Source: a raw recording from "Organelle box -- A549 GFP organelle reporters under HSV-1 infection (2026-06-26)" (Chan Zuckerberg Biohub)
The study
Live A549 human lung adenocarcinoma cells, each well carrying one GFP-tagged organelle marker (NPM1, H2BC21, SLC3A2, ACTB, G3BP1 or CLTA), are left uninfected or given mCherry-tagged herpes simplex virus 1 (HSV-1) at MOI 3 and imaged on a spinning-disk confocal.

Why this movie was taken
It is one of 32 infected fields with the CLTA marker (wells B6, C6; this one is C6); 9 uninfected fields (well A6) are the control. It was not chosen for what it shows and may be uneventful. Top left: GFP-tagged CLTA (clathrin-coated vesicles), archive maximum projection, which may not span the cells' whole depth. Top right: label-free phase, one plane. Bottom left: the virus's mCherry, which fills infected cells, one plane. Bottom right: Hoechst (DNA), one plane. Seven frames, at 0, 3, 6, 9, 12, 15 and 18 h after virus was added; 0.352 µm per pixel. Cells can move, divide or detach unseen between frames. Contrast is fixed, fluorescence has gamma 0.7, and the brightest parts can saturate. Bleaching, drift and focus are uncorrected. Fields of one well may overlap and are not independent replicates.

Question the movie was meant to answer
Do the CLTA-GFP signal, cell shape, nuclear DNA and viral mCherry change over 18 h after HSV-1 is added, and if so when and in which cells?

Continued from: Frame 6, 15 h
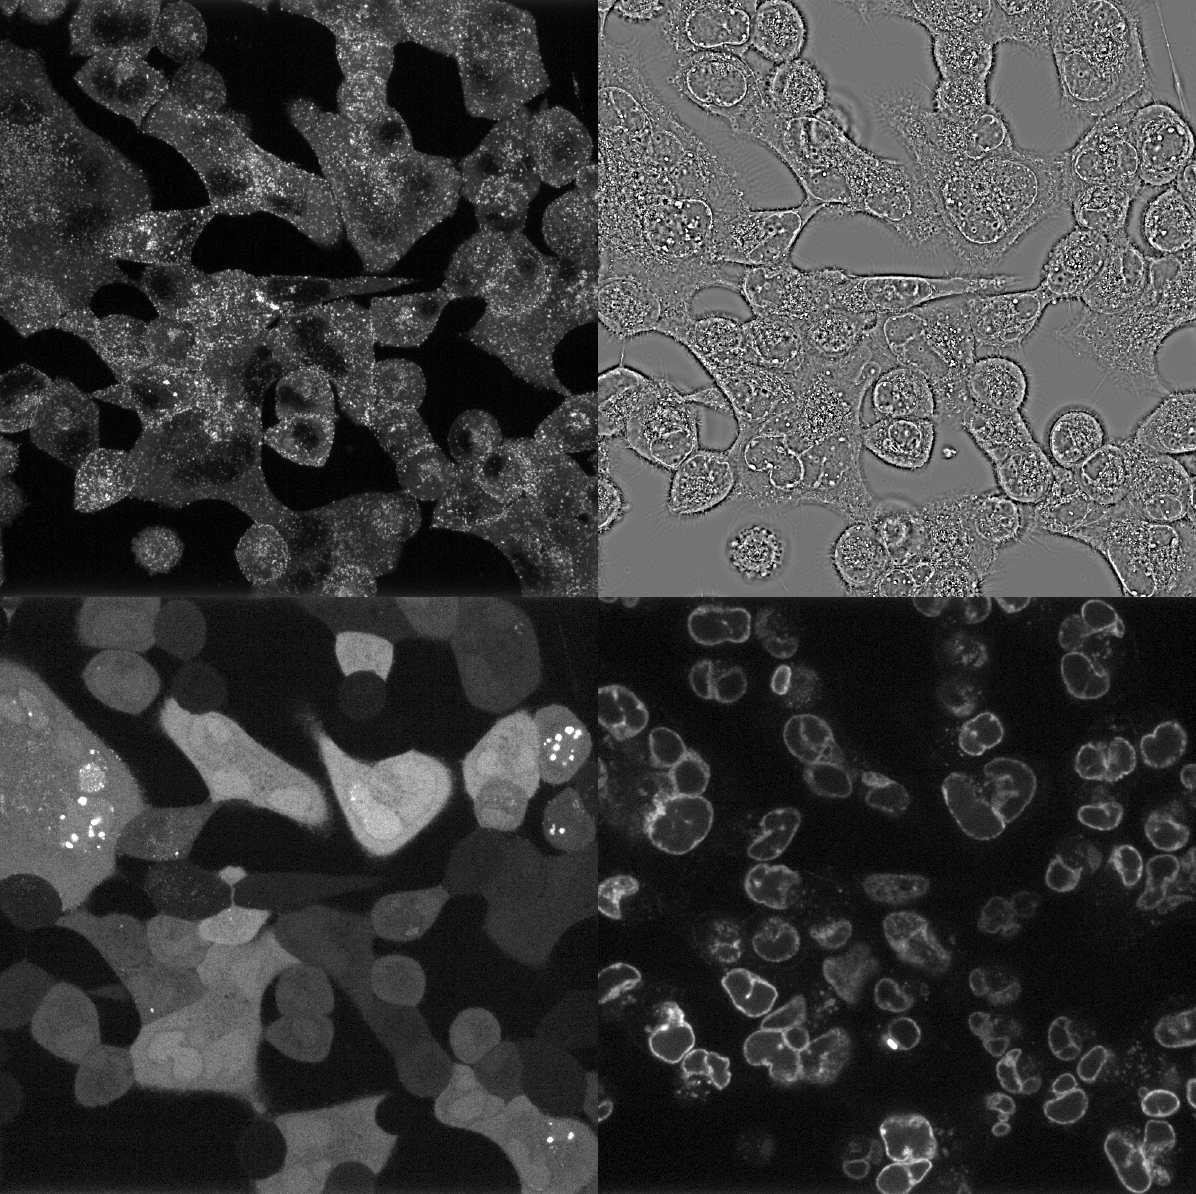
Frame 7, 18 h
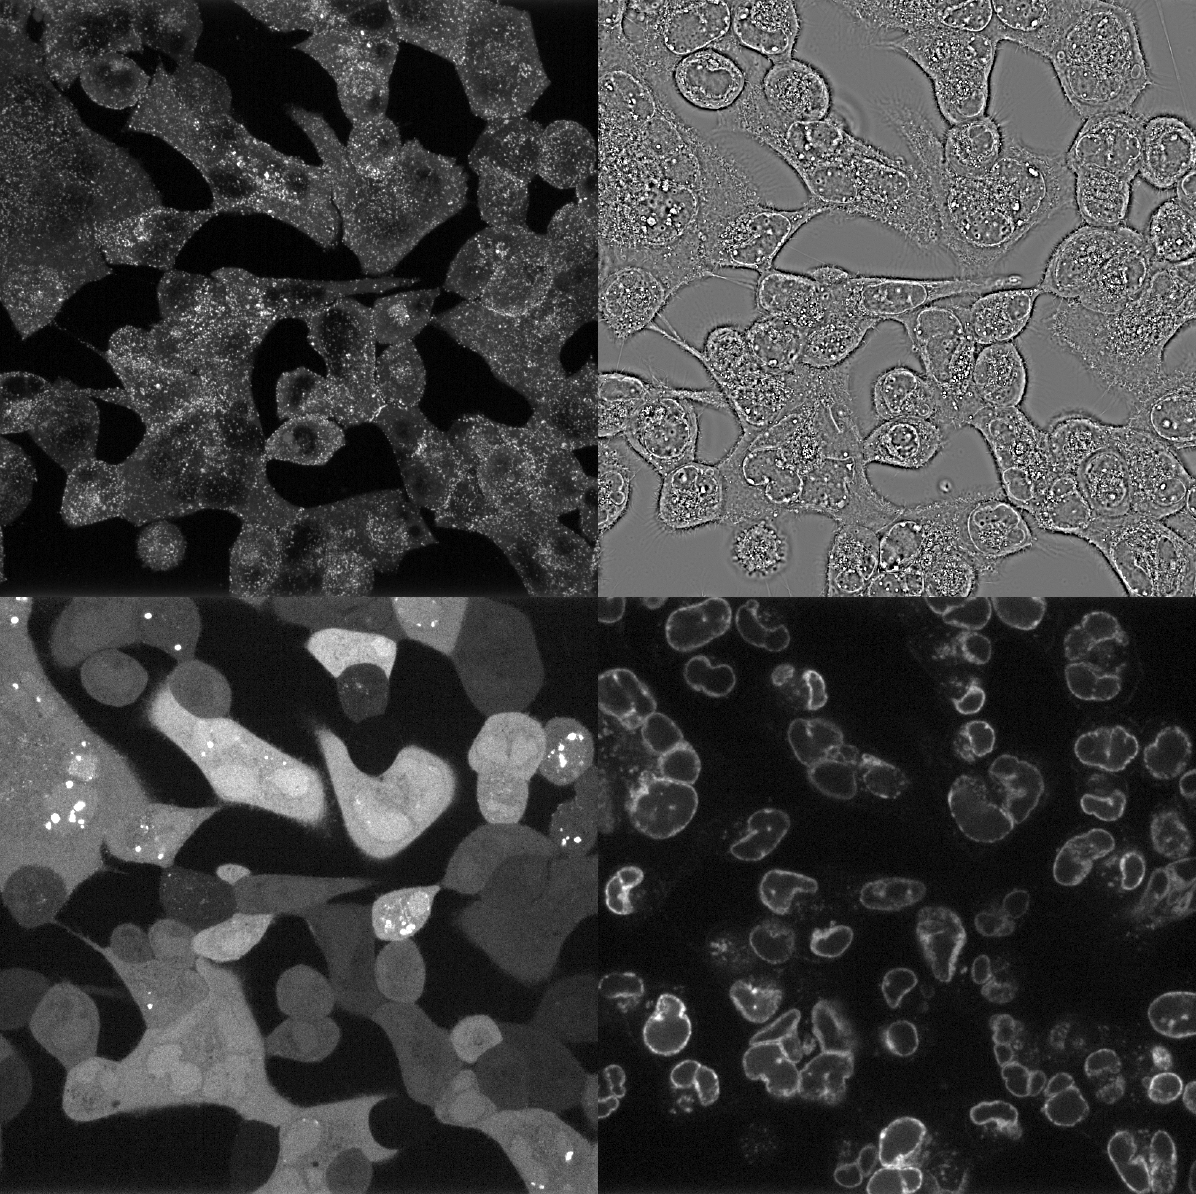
Infected cells now probably fuse with neighbours, while viral gene expression keeps rising. At 15 h the angular cell beside the broad, flat cell had roughly half to two-thirds of its mCherry and a sharp border; now its mCherry nearly matches that cell's with no clear step, as cytoplasmic mixing would produce. A small rounded cell has likewise tripled in mCherry to match the multinucleate cell in the lower part of the sheet, whose nuclei remain crowded together. In both pairs CLTA puncta stay denser in the smaller cell, and the rounded cell keeps a phase-visible edge. Soluble protein may have equalized before organelles mixed, although overlap or independently rising expression remains possible.

The needle-like cell has brightened about threefold, and several cells have gained mCherry foci, most clearly a small tapered cell that is now much brighter. Such foci may be viral assemblies or protein aggregates. Hollow, rimmed nuclei remain common, at about 80%, many lobed or indented.

Clathrin coats persist as scattered puncta, with few compact juxtanuclear clusters, suggesting altered organization without wholesale coat loss. Uninfected sheets keep their clusters to 18 h, so this loss accompanies infection. Most cells remain attached and retain mCherry, and nuclear number has barely changed since 15 h, so widespread lysis has not occurred. The isolated rounded cell is still negative in this plane.

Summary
HSV-1 takes over A549 nuclei to replicate its DNA and uses trans-Golgi or endosomal membranes, where clathrin coats also work, to envelop new virions. At 0 h the cells formed a nearly confluent sheet with CLTA-GFP puncta and juxtanuclear clusters. By 3 h they were loosening, before any convincing viral mCherry. Expression was detectable in a few cells by 6 h (about 15% of nuclei), reached about half by 9 h, four-fifths by 12 h and nearly all by 15 h, with levels still very uneven. Nuclear emptying followed: Hoechst-rimmed, hollow nuclei rose from about 8% at 6 h to 28%, 55%, 72% and 80% at 9, 12, 15 and 18 h, probably because replication compartments displaced host DNA. Compact clathrin clusters changed little to 3 h, eased slightly by 6 h, then fell to about a quarter of their starting number by 12 h, while puncta persisted. Retraction was fastest between 6 and 9 h, gaps were widest at 12 h, and respreading afterwards was slight. Several neighbours apparently merged, the earliest candidate by 9 h, and most cells remained attached at 18 h.

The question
The movie answers largely. Viral mCherry appears between 3 and 6 h and rises in nearly all cells by 15-18 h. Nuclear DNA changes earliest in the broad, flat cell and parts of a few other nuclei at 6 h, and in most nuclei by 12-15 h. Cell shape changes from 3 h, peaks near 12 h and reverses little, including in cells without detectable mCherry. CLTA-GFP changes mainly in arrangement, from 9 h onward. Two uninfected fields of well A6 did the opposite or stayed unchanged: their gaps closed, their compact clusters persisted, no more than 4% of nuclei scored hollow at any time, and mitotic figures appeared from 9 h. Two other infected fields, one from another well, reproduced the late retraction, cluster loss and hollow nuclei, at somewhat different times. Infection is therefore the likely cause of these later changes. The controls began sparser and share one well, and the slight loosening at 3 h was nearly absent from the other infected fields, so that step remains unassigned. Projection of contracted cells still weakens the clathrin reading.

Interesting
First, neighbouring cells may fuse repeatedly. Between 6 and 9 h the brightest cell's mCherry area grew from about 440 to 1,100 µm² and came to cover two nuclei; by 18 h the angular cell nearly matched the broad, flat cell, and a rounded cell matched the lower multinucleate one. CLTA puncta density still differed across the last two borders, so soluble protein may mix before organelles. Confidence is moderate. Mixing two differently labelled cell populations, with frequent membrane imaging, would test this.

Second, mCherry foci form inside nuclei, in the Hoechst-poor interior, growing from faint specks at 6 h to large foci at 9 h, and they do not track brightness: at 15 h some moderately bright cells hold large foci while brighter cells lack them. They could be assembly sites or aggregates of a tagged protein, as tagged VP26 can form (PMC3432071). The location and mismatch are fairly certain, the meaning is not. Identifying the tagged protein and staining capsid and replication proteins would help.

Third, the compact clathrin clusters disappear mainly between 6 and 12 h, as expression spreads, rather than at entry. One candidate cause is microtubule loss, since ICP0 dismantles microtubules in infected cells (PMC2882321), which would scatter the trans-Golgi; nothing here reports microtubules. Confidence in the timing is moderate, in the cause low. Imaging tubulin and a trans-Golgi marker with z-stacks would test it.

